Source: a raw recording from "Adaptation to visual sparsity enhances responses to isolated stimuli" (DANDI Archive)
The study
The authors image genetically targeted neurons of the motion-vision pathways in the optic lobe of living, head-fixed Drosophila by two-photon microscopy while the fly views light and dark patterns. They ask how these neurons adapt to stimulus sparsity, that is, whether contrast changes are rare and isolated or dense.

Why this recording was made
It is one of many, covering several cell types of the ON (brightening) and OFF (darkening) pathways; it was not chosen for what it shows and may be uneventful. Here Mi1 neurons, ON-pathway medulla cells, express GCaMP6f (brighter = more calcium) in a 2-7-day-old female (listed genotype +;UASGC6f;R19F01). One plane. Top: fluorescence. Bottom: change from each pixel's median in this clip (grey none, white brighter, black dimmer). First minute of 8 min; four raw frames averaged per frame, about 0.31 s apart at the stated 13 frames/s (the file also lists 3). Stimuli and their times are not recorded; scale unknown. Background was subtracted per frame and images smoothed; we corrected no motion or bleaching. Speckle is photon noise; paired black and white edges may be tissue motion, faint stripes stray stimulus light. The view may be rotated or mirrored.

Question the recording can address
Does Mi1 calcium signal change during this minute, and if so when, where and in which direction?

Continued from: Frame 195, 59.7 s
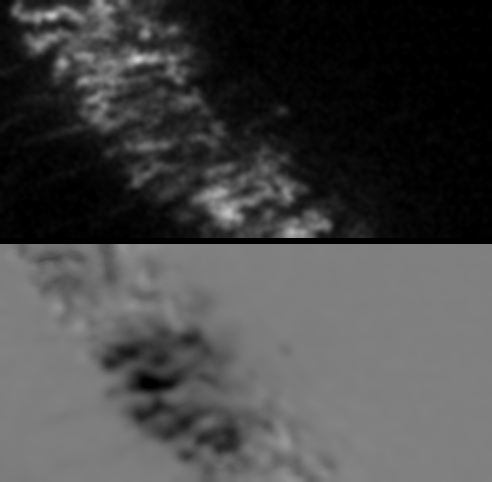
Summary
Mi1 neurons carry ON signals column by column through the medulla. In other work, light reduces L1's glutamate release and chloride channels at several synapses turn this into Mi1 excitation (PMC6845231); Mi1 takes up calcium and drives T4. Here the band starts low, steps up at 0.3 s, probably partly because illumination is starting, and climbs to 4.0 s as the tissue settles. At 4.3 s nearly the whole band brightens, falling by 4.9 s; signal rises again to a peak at 7.4 s. Sharp Mi1 responses then recur near 13.2, 19.7, 25.5, 31.7, 37.5, 44.0, 49.8 and 56.0 s, each lasting about one to two seconds. They alternate in direction: from the cluster side toward the thick branches at 13.2, 25.5, 37.5 and, less clearly, 49.8 s, and the other way at 19.7, 31.7, 44.0 and 56.0 s. Slower changes lie beneath: a raised plateau until about 14 s, a low thick-branch end at 24 s and from 28 to 37 s, and a deepening loss around the cluster and middle columns after 39 s. Displacement and altered branch patterns accompany many of these, so tissue movement or focus probably causes much of the slow part.

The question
Yes. Mi1 calcium rises repeatedly during this minute, very probably in response to the stimulus. The band brightens by about a third at 4.3 s, and by roughly a quarter to a half in each response from 19.7 s, with the thick branches often rising most. A second Mi1 fly recorded from its start responds at these times to within about 0.3 s, and in the same alternating order. Independent movement would not do this, although movement or refocusing enlarges some steps (4.3, 49.5, 56.3 s). The regular sweeps suggest a bright feature passing back and forth over the visual field; its form is unknown because stimuli were not recorded. The slow regional rises and falls cannot be assigned to vision, and adaptation to sparsity cannot be judged.

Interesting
1. The responses are separated alternately by about 5.7 and 6.4 s. A feature shuttling across the screen would pass an off-centre patch of visual space at such unequal intervals. I hold this with moderate confidence; the stimulus log, or mapping each column's receptive field, would test it.

2. Neurites beside the band brighten with the arbors in nearly every response (for example 4.3, 31.7, 37.5, 56.0 s). Calcium probably rises along whole Mi1 cells, though both structures may also enter focus. Ratio imaging against a calcium-insensitive red protein would separate these.

3. The middle and cluster columns still respond at 49.8 and 56.3 s while their resting signal is about half its median. Either their resting calcium has fallen or a different plane through the same cells is being imaged. I favour a focal offset, because branch pattern and position change with it. Imaging several planes, with the red protein, would distinguish these.

